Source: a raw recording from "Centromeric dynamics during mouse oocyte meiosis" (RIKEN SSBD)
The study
Confocal time-lapses of mouse oocytes in meiosis, following SUMO, PIAS ligases, Sgo2 and PP2A at centromeres, and centromeric cohesion.

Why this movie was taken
It is one of several recordings of oocytes expressing tagged SUMO1, SUMO2 or SUMO3, apparently made to follow where each SUMO goes during meiosis. Here it is SUMO1 in its conjugatable (gg) form, going by the folder name; "NG" in the file name is probably the green tag. No drug or other treatment is stated. Left panel: fluorescence, a maximum projection of 10 planes 2.7 µm apart, so depth is lost. Green is tagged SUMO1; magenta is not named for this set but is probably H2B-mCherry (chromosomes). Right panel: transmitted light, middle plane only. 0.085 µm per pixel, field 30 µm. 59 frames about 10 min apart, 0 to 581 min; 24 are missing and black. Time zero is the first frame, and the meiotic stage there is not recorded. Jumps of the whole field are probably the microscope re-centring. Images are smoothed, gamma 0.8, with one fixed contrast per channel for this movie, so a weak channel can show mostly background; bleaching is uncorrected.

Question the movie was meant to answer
Where is the tagged SUMO1 signal relative to the chromosomes, and does its distribution or level change over time?

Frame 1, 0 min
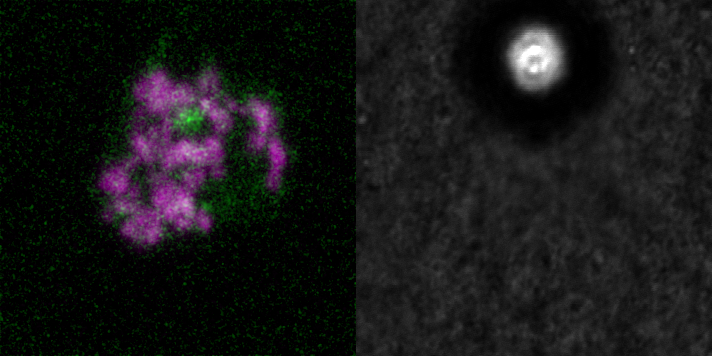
This is a mouse oocyte in meiosis, the division that should pair off homologous chromosomes, hold them on a spindle until anaphase I, and send half into a polar body while cohesion at the centromeres survives for meiosis II. SUMO1 is a small protein that the E1 enzyme, Ubc9 and ligases such as PIAS attach to target proteins, and that SENP proteases remove. The tagged form here can be conjugated, so the signal mixes free and attached SUMO1. Other oocyte work places SUMO1 on the spindle and SUMO2/3 more at centromeres [PMC4616058]; this recording asks where SUMO1 goes over time.

The chromosomes, probably marked by H2B, are condensed but unaligned, forming irregular clumps across about 16 µm with one strand set apart. No nuclear outline or nucleolus shows in transmitted light, so the oocyte is probably just past nuclear envelope breakdown, in early prometaphase I. The bright refractile sphere is probably an oil droplet and does not coincide with the SUMO1 focus.

SUMO1 is enriched on the chromatin itself, about three times brighter there than in the space just outside it and following the chromatin's own pattern. It is brightest in one patch 2–3 µm wide in a gap between chromosomes. A fainter haze fills a rounded domain about 17 µm across around them, probably the former nucleus. The patch could be a nucleolar or nuclear-body remnant, or material at a forming spindle pole; projection prevents choosing.

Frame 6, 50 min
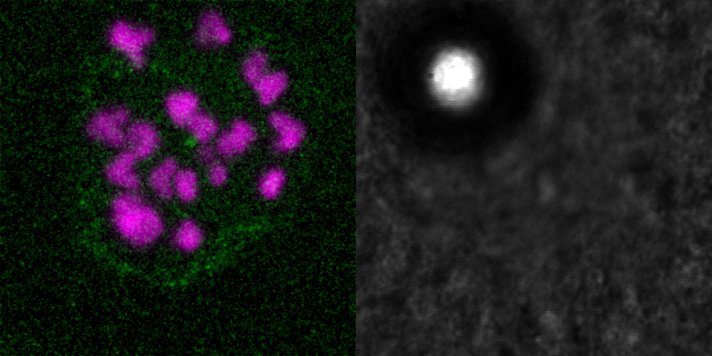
The oocyte is moving through early prometaphase I: its chromosomes compact and separate into individual bodies. The tangled clumps are partly resolved by 20 min, and by 50 min about 17 compact bodies lie scattered over roughly 18 × 20 µm. These are probably most of the 20 bivalents, some overlapping in projection. Condensin compaction and outward pushing by a growing microtubule ball would explain this, though microtubules are unlabelled. No metaphase plate has formed.

SUMO1 leaves the chromatin meanwhile: its clear enrichment there at 0 min is gone by 20 min. Its central patch shrinks to a compact spot by 20 min and a faint speck by 50 min. Deconjugation by SENPs, or escape of nuclear SUMO1 as the envelope opens, could do this. The shrinkage favours a nuclear remnant over a growing spindle pole. Bleaching alone is unlikely, because a faint SUMO1 outline about 20 µm across already surrounds the chromosome set at 20 min and is stronger along one side by 50 min. An outline enclosing all the chromosomes fits SUMO1–RanGAP1 on nuclear-envelope remnants better than a spindle pole, although the edge of the assembling spindle remains possible.

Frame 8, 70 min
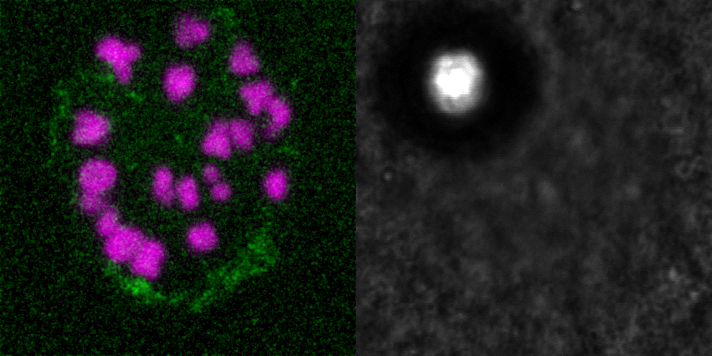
The bivalents are spreading outward, probably toward the belt-like arrangement mouse oocytes form around their young spindle in prometaphase I. On one flank, chromosomes leave the interior and line up in a curved row, and the large clump there opens into a chain. The occupied region lengthens to about 23 µm and its centre partly clears, though several bivalents remain inside. Growing microtubules and chromokinesins probably push them outward; neither is labelled.

SUMO1 meanwhile builds up at the periphery. The thin arc is brighter by 60 min and by 70 min has gathered into two uneven patches, one beside the chromosome row and a longer one of about 9 µm, with fainter strands elsewhere around the rim. The central speck fades almost into noise. SUMO1 lies mostly outside the chromosomes and does not mark centromeres clearly. Patchy brightening could mean SUMO1–RanGAP1 or other substrates gathering on pole material, but clustering envelope remnants would look similar. No bipolar axis is evident yet.

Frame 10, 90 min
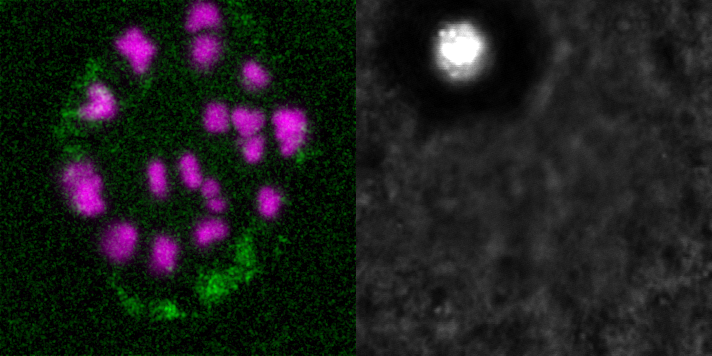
The bivalents are still rearranging in prometaphase I, now more as individuals. The crowded chain on one flank opens into spaced bodies by 90 min, and a merged interior group resolves into three. Microtubule pushing or early kinetochore sliding could separate them. Two small interior lobes stay paired throughout, as expected for one small bivalent whose homologues are still linked. About 17 bodies remain distinguishable, with no plate.

SUMO1 material consolidates outside the chromosomes. Its long band is still continuous at 80 min but breaks into thicker, brighter clumps by 90 min. The largest stays about 4 µm from the nearest chromosome centre, while smaller clumps on the same arc lie farther out, at about 5 µm. A weaker patch builds on the opposite flank and overlaps one bivalent, although projection may simply stack them. Clumping could be MTOC-associated material gathering, or envelope remnants aggregating; position does not separate the two. SUMO1 marks no consistent paired centromeric spots, and two defined poles are not yet evident.

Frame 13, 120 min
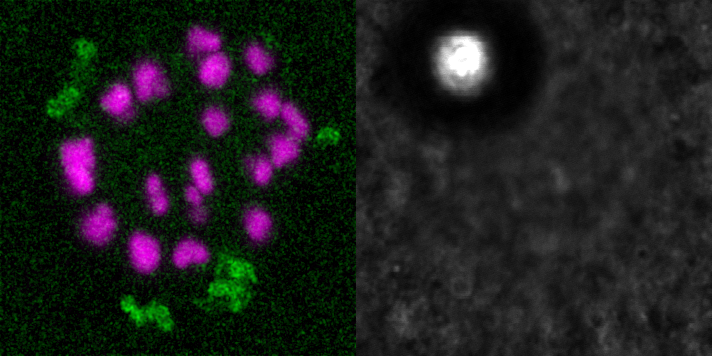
The oocyte remains in prometaphase I while its SUMO1 material gathers into fewer, denser bodies outside the chromosomes. By 120 min the long band has contracted to a mass about 5 µm across beside a separate smaller clump. The diffuse patch on another flank has become two lobes, and a small body has detached from the chromosome edge opposite. The SUMO1 overlapping a bivalent at 90 min is clear of it by 120 min, so that was projection stacking or brief contact rather than stable chromosomal SUMO1.

Several unequal bodies spread around the rim do not make two poles. They could be MTOC-associated material not yet sorted by motors, or nuclear-envelope or pore remnants carrying SUMO1–RanGAP1. In other mouse oocytes, however, MTOCs break into smaller pieces after envelope breakdown [PMC4501430], whereas this material is condensing into fewer bodies, which sits better with remnants.

About 18 bivalents now form a more even ring with four bodies still inside, perhaps a prometaphase belt seen partly end-on. A crowded flank cluster has spread into a chain, while the small two-lobed bivalent stays linked. SUMO1 still marks no paired centromeric spots.

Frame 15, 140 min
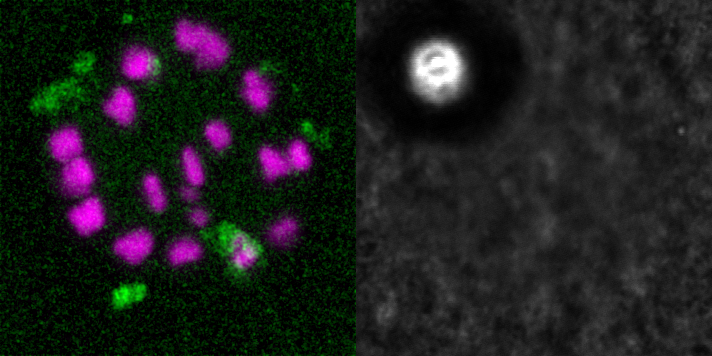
The oocyte remains in prometaphase I, with its bivalents still shifting around the ring. Two on one flank travel along the rim toward the largest SUMO1 mass, roughly 2–3 µm in the first 10 min; the leader overlaps the mass by 140 min. Kinetochore or arm-based motors probably carry them along microtubules. The two small interior lobes draw apart from about 1.6 to 2–2.5 µm with a gap between them, so my claim that they stay linked is now less secure: they could be a stretched bivalent with a thin connection, separate univalents, or unrelated neighbours.

SUMO1 bodies keep remodelling unequally. The two-lobed clump condenses by 130 min into the brightest body, while the largest mass contracts and moves inward and the small body opposite fragments. Overlap with a flank bivalent at 130 min is gone by 140 min, which suggests brief contact or stacking. The new overlap could be the same, or spindle material meeting a chromosome. Neither two poles nor a plate is evident.

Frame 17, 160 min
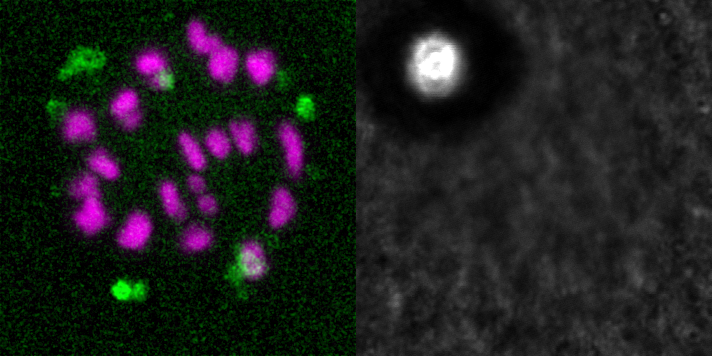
The oocyte is still in prometaphase I and its bivalents resolve further. A merged clump on the rim opens into two bodies and the flank chain rearranges, so about 19 bivalents are now distinguishable, close to the expected 20. One bivalent has probably moved inward from the opposite flank, though the 20-min gap makes this identification uncertain. Several bodies look more elongated, consistent with early tension or simply rotation. The two small lobes stay about 2 µm apart and shift together, which supports a linked bivalent over separating univalents.

SUMO1 remodels in both directions: weak fragments on one flank become a compact, brighter body, while the brightest clump resolves into two. The mass meeting a bivalent dwindles, yet their overlap persists, and another bivalent keeps SUMO1 at its edge. This makes local association more plausible, although stacking remains possible. Most bivalents lack SUMO1 foci, and the bodies still ring the chromosomes without forming two poles.

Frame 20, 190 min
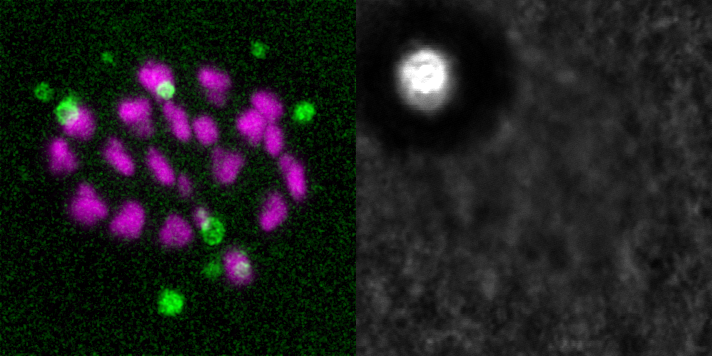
The oocyte is still in prometaphase I, but its bivalents are moving from a ring into a more evenly filled field. Those on one side of the ring shift inward and the central gap partly closes. Several elongated bivalents now lie roughly parallel, as expected if microtubules are beginning to pull homologues along a common axis, though some already leaned this way at 160 min. About 20 bodies can be counted if the two small lobes are one bivalent, which supports that reading. The lobes are now about 3 µm apart, up from 2, which could be stretch or loss of the link.

SUMO1 material rounds up: the large irregular mass is replaced by compact bodies, and the doublet by one sphere. The 30-min gap prevents tracing each, but cohesive or motor-driven compaction is likely. Four bodies touch or overlap chromosomes, including one small lobe, possibly through stacking. Most bivalents still lack SUMO1 foci, and the scattered bodies define no two poles.

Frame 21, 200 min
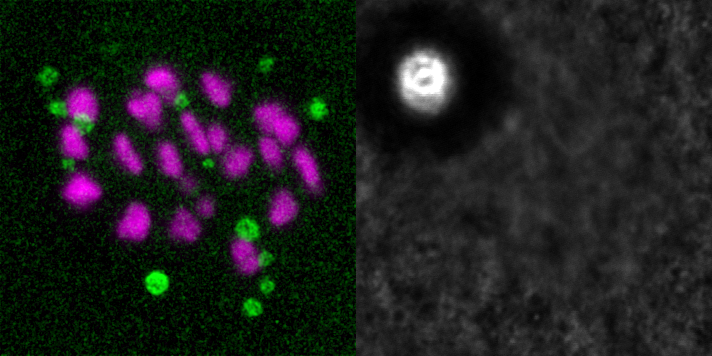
The oocyte remains in prometaphase I, with its bivalents keeping roughly their places and no plate forming. Several elongated bivalents still share nearly the same tilt 10 min later, which favours real tension along a common microtubule axis over chance rotation. The two small lobes come back from about 3 to 2.5 µm, so their widening at 190 min was not steady separation; a stretching, still-linked bivalent remains likely.

SUMO1 contacts turn over faster than the chromosomes move. The body touching a small lobe is gone from it, and a similar one now abuts the flank bivalent, whose own overlapping SUMO1 no longer lies on it. This weakens my suggestion of stable local association. SUMO1 bodies rise from about ten to thirteen, including a small one among the bivalents, through splitting or better capture between widely spaced planes. Some look dimmer inside, perhaps shell-like condensates or membrane-associated material. They gather loosely on two opposite flanks, but outliers remain, so poles are unproven.

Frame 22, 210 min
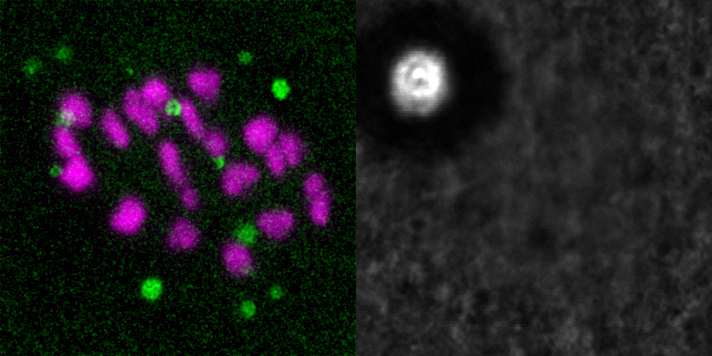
The oocyte remains in prometaphase I, with its bivalents turning and sliding locally rather than forming a plate. Two neighbours near the centre go from side by side to end to end, and a merged pair on one flank opens into separate bodies, probably through kinetochore pulling and arm pushing. Several central bivalents keep their shared tilt, but one near the rim rounds up and another now lies crosswise. This weakens my case for a single microtubule axis. The upper small lobe can no longer be distinguished from the tip of an elongated bivalent, so whether the two lobes are linked cannot be tested here.

SUMO1 bodies stay close to thirteen. One among the bivalents again shows a dim centre, supporting a shell-like form, whereas the large flank body looks more diffuse. Small bodies now touch both outer ends of the end-to-end pair, tempting as a centromeric link, but most bivalents have none and stacking remains possible. Two poles are still not evident.

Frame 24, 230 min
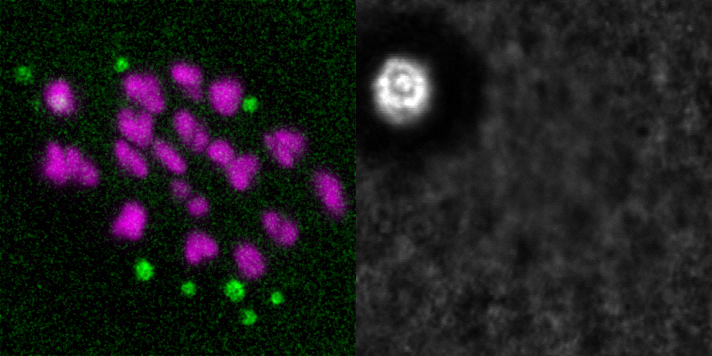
The oocyte is still in prometaphase I, but its spindle is probably becoming more directional: most elongated bivalents now share one tilt, including several outside the centre. This restores the case for a common microtubule axis that I weakened at 210 min, though no plate has formed. The two small lobes are distinguishable again, about 2 µm apart along that tilt, favouring a linked bivalent under tension.

SUMO1 clears from among the bivalents. Both contacts on the end-to-end pair are gone by 220 min, and a body over another bivalent's tip then is absent by 230, arguing against a stable centromeric link. One diffuse flank body has probably moved outward, appearing as a bright shell at 220 min. Five bodies now form an arc about 11 µm long on one side, with a looser group opposite and one overlapping a bivalent. This polarised arrangement, roughly compatible with the tilt, modestly favours pole-associated material, although neither group has focused and membrane remnants transported along microtubules could look similar.

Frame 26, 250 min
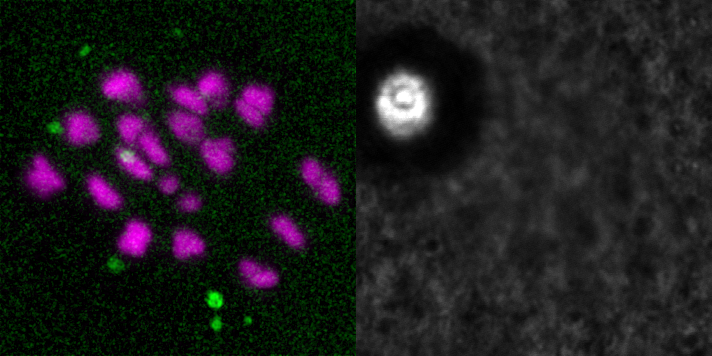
The oocyte is still in prometaphase I, with tension along a common axis apparently holding: most elongated bivalents keep their shared tilt 20 min later, although several rim bodies remain rounded and no plate has formed. A merged pair on one flank has probably opened into two bivalents about 5 µm apart. The two small lobes lie about 2.4 µm apart along the same tilt, still consistent with a stretched, linked bivalent.

SUMO1 is now being lost from its bodies: the total signal they hold falls by about half in 20 min, although the chromosomes have not yet drawn together. On the side of the five-body arc, three bodies now lie within about 3 µm, the brightest with a dim centre, while a fourth is faint and stands apart; opposite, only small or weak bodies remain. Merging alone would keep the total, so deconjugation, dispersal or drift out of the sampled planes is more likely. The line between the groups roughly follows the bivalent tilt, but with both sides dimming, two pole-like foci are not established.

The rim bivalent that overlapped SUMO1 appears clear of it, with a body just outside, while a ring-like body now overlies one end of a central bivalent. This turnover again argues against stable centromeric SUMO1.

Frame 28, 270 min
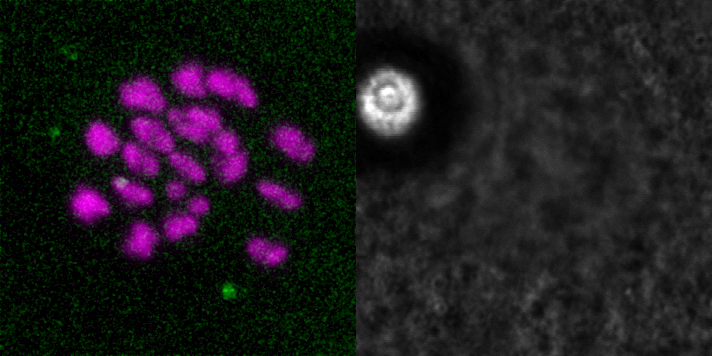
The oocyte is still in prometaphase I, but its bivalents are now drawing together, probably early congression as kinetochores engage spindle microtubules. Bodies on both flanks move inward, and the chromosome field shortens from about 26 to 20–21 µm along its longer dimension. Opposite flanks converge, so a whole-field shift cannot explain it. Most elongated bivalents keep their shared tilt, while three on one flank remain apart and no plate exists. The small lobes stay about 2.4 µm apart, again consistent with a linked bivalent.

SUMO1 falls back outside the chromosomes: three clustered bodies are replaced by one dimmer focus, and only faint specks persist on the opposite side. Simple coalescence should have made a brighter body, so deconjugation, dispersal or loss from the sampled planes is more likely. This weakens the case for SUMO1 steadily building two poles. A SUMO1 spot still overlies one end of an interior bivalent, perhaps the same one, but its absence elsewhere argues against general centromeric recruitment.

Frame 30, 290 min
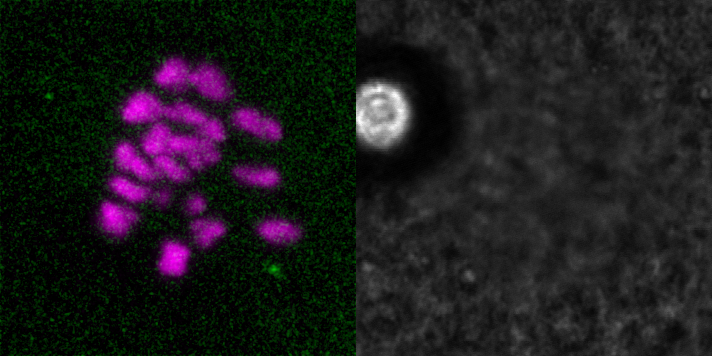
The oocyte is in late prometaphase I and still congressing. Its bivalents draw together mainly along the axis they share, while the chromosome field shrinks from about 21 to 17 µm that way but not across it. This is what balanced pulling on paired kinetochores should do, and it supports a bipolar spindle, although microtubules are unlabelled. The three outlying bivalents now all lie elongated along roughly that axis; two have moved closer to the main group, and the third still lags. Central bivalents crowd and overlap, but no tight plate exists. The small lobes separate slightly, from 2.4 to about 2.8 µm, and one fades, probably by leaving the sampled planes.

SUMO1 leaves the end of the interior bivalent by 280 min, again arguing against stable centromeric SUMO1. A speck outside that flank is transient. One focus persists beyond the chromosomes but dims, with only a faint speck on the opposite side. So congression proceeds without visible SUMO1 accumulation at chromosomes or two clear poles.

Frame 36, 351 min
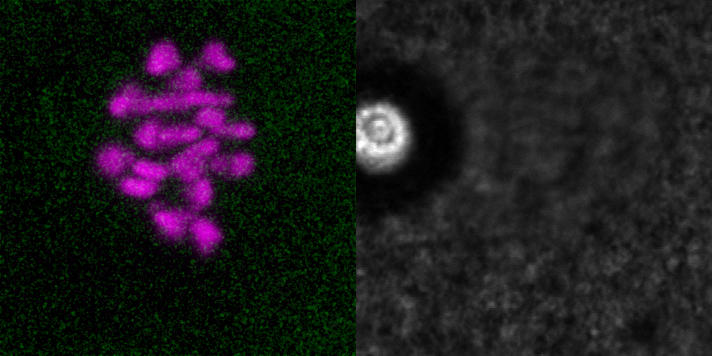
The oocyte is still in late prometaphase I, but its lagging bivalents have now joined the main group. Two of the three outliers are drawn in by 311 min, and by 351 min none stands apart. The chromosome field narrows along the shared axis from about 17 to 14 µm, mostly in the first 20 min, yet stays about 18 µm across, as balanced kinetochore pulling in a bipolar spindle would produce. No tight plate or separated homologue sets exist. The shared tilt has turned by perhaps 15–20°, so the spindle is probably reorienting. One chromatin strand about 10 µm long probably includes overlapping bivalents, possibly one strongly stretched. The small lobes remain about 2.8 µm apart at 311 min, then can no longer be identified.

SUMO1 loses its last clear focus by 311 min and forms none by 351 min, either on chromosomes or where poles should lie. Deconjugation or dispersal is plausible, although bleaching or loss from the sampled planes could contribute. Persistent pole-associated SUMO1 is therefore unsupported here.

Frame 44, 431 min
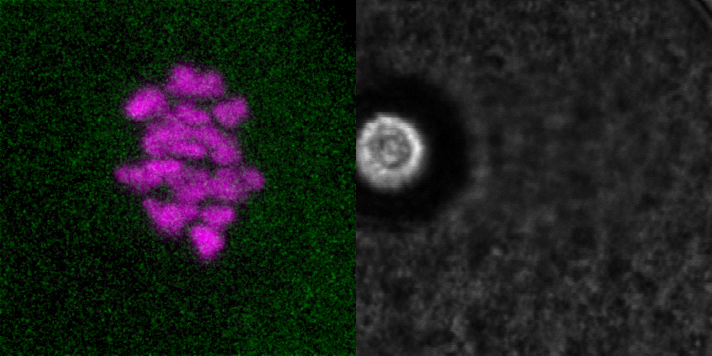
The oocyte is still in late prometaphase I, approaching metaphase without reaching a tight plate. Its bivalents pack closer only slowly, the set going from about 13 × 18 to 12.5 × 16.5 µm. They loosen around gaps at 391 min, then crowd again, as if kinetochores are still adjusting their attachments. Most elongated bivalents lie along a similar axis at 421–431 min, and no homologue sets separate. The 10-µm strand resolves into separate bodies by 361 min, so it was overlapping bivalents, not one stretched bivalent.

The oocyte's edge enters a corner of the field by 431 min, about 12 µm from the nearest chromosomes and 17 µm from the centre of the set. This could be early spindle migration toward the cortex, but re-centring or rotation of the oocyte would also explain it.

SUMO1 forms no foci at chromosomes or likely poles. Its diffuse haze roughly doubles from its low at 351 min and stops near the oocyte edge, so at least part is cytoplasmic; free SUMO1 or autofluorescence could produce it. Bleaching alone would not raise it.

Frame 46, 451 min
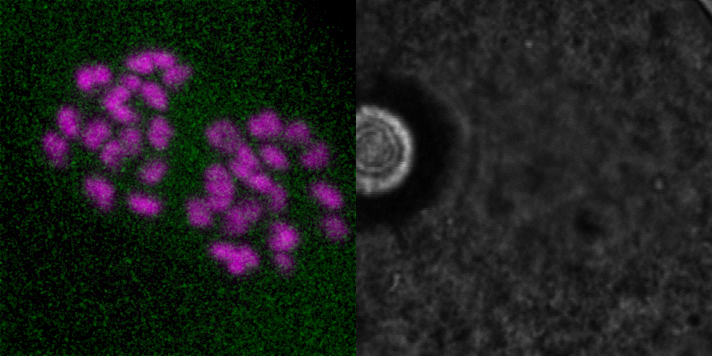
The oocyte has entered anaphase I: its homologues have parted into two sets about 13 µm apart, centre to centre, within 20 min after hours of slow congression. In other oocyte work, APC/C activates separase, which cleaves arm cohesin, while Sgo2–PP2A protects centromeric cohesin. Each set has roughly 16–18 distinguishable bodies, near the expected 20 allowing for overlap, which fits sister chromatids staying paired. No clear laggard lies between the sets, so separation looks fairly synchronous. They part roughly along the earlier shared tilt, strongly supporting a bipolar spindle. My 431-min reading of late prometaphase was probably too cautious: that loose array was likely already a working, broad metaphase.

No polar body is visible. The oocyte edge is still about 11 µm from the nearest chromosomes.

SUMO1 forms no foci on chromosomes or likely poles. Its haze is, however, about twice as bright over the spindle region as some 14 µm away. This zone spans the gap and reaches over the sets, with no sharper band at the midzone. It could be SUMO1 on the spindle, or soluble SUMO1 where the spindle excludes yolk and organelles; it does not show central-spindle enrichment by itself.

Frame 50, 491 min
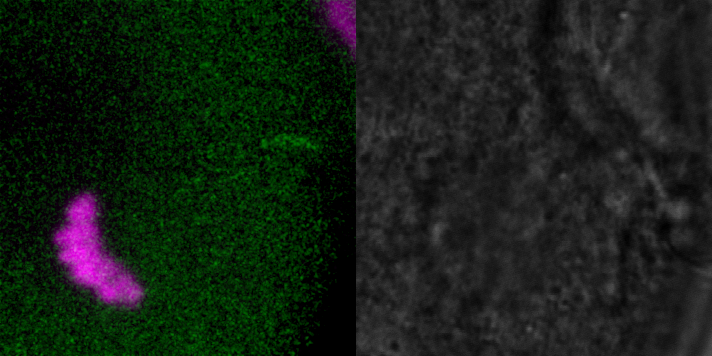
The oocyte is completing meiosis I, probably in telophase I. One set of homologues has packed from separate bodies into a curved bar about 11 × 3 µm, lying across the division axis with its ends trailing toward the other set, as poleward pulling would leave it. The second set is mostly out of the field, at least 28 µm away, against 13 µm at 451 min. Spindle elongation probably drove this, and a membrane-like boundary now runs between the sets, so the outer one is probably in the first polar body. The axis has turned by roughly 60°, through rotation of the spindle or of the whole oocyte.

SUMO1 reappears as a streak about 5 µm long between the sets, beside that boundary and away from chromatin. This position suggests remnant central spindle or midbody, perhaps holding SUMO1-modified proteins, although free SUMO1 trapped there is possible. The dense part of the chromosome bar also carries a weak SUMO1 excess, roughly a fifth above the surrounding haze. Equally bright chromosomes showed none before anaphase, so spill-over from the chromosome marker is unlikely, but the dense packing could contribute.

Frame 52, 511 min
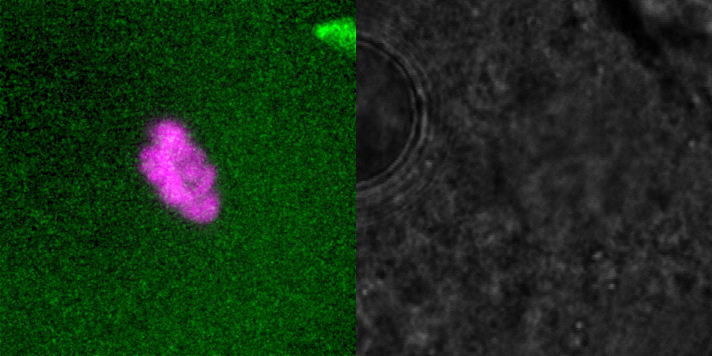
The oocyte is finishing meiosis I, and SUMO1 concentrates strongly on the polar-body side of the division, probably in the midbody. The faint streak of 491 min is succeeded by a bright, tapered body at least 3.5 × 2.5 µm, cut by the field edge. It lies beside the boundary region and about 16–18 µm from the retained chromosomes, close to the streak's distance, which supports central-spindle material compacted by the closing furrow. SUMO1-modified midbody proteins could accumulate there, but trapped free SUMO1, or a body inside the polar body, would look similar.

The retained homologue set shortens from about 11 to 10 µm and broadens from 3 to 4–5 µm, with a dimmer patch opening on its midbody side. Poleward tension is probably relaxing before the meiosis II spindle forms, although a tilted bar would also look wider. The chromosomes stay condensed and keep a weak SUMO1 excess, up to about a quarter above the haze where they are densest, without distinct spots. A brief wave of chromosomal conjugation as CDK1 activity falls would fit, but compaction alone could contribute.

Diffuse SUMO1 also doubles across the cytoplasm in 20 min, which bleaching cannot explain; continued synthesis or a changed imaging depth could.

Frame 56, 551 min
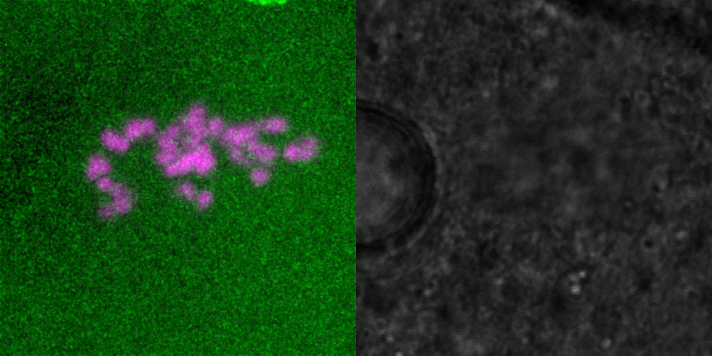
The oocyte has left telophase I and is probably entering prometaphase II, with its retained chromosomes spreading apart while still condensed. No nucleus reforms, as expected if CDK1 activity rises again between the divisions. By 521 min the bar broadens around an open centre, supporting real loosening at 511 min over mere tilt. It becomes a chain about 16 µm long and 3 µm wide by 541 min, then separate bodies across roughly 20 × 10 µm by 551 min. Growing microtubules and chromokinesins probably push them outward again, although the narrow chain could be a ring seen edge-on. Several bodies are two-lobed, fitting sisters still joined by protected centromeric cohesin, but neighbours could look similar.

SUMO1 still shows its weak excess on the packed chromosomes at 521 min, but not once they open into the chain at 541 min, so it was brief or depended on packing. Its bright body persists about 14–18 µm away, at or beyond the boundary and largely cut off by the field edge, which suits a lasting midbody or polar-body material. The cytoplasmic haze keeps rising, by about 40% over the interval, so spreading needs no visible SUMO1 foci.

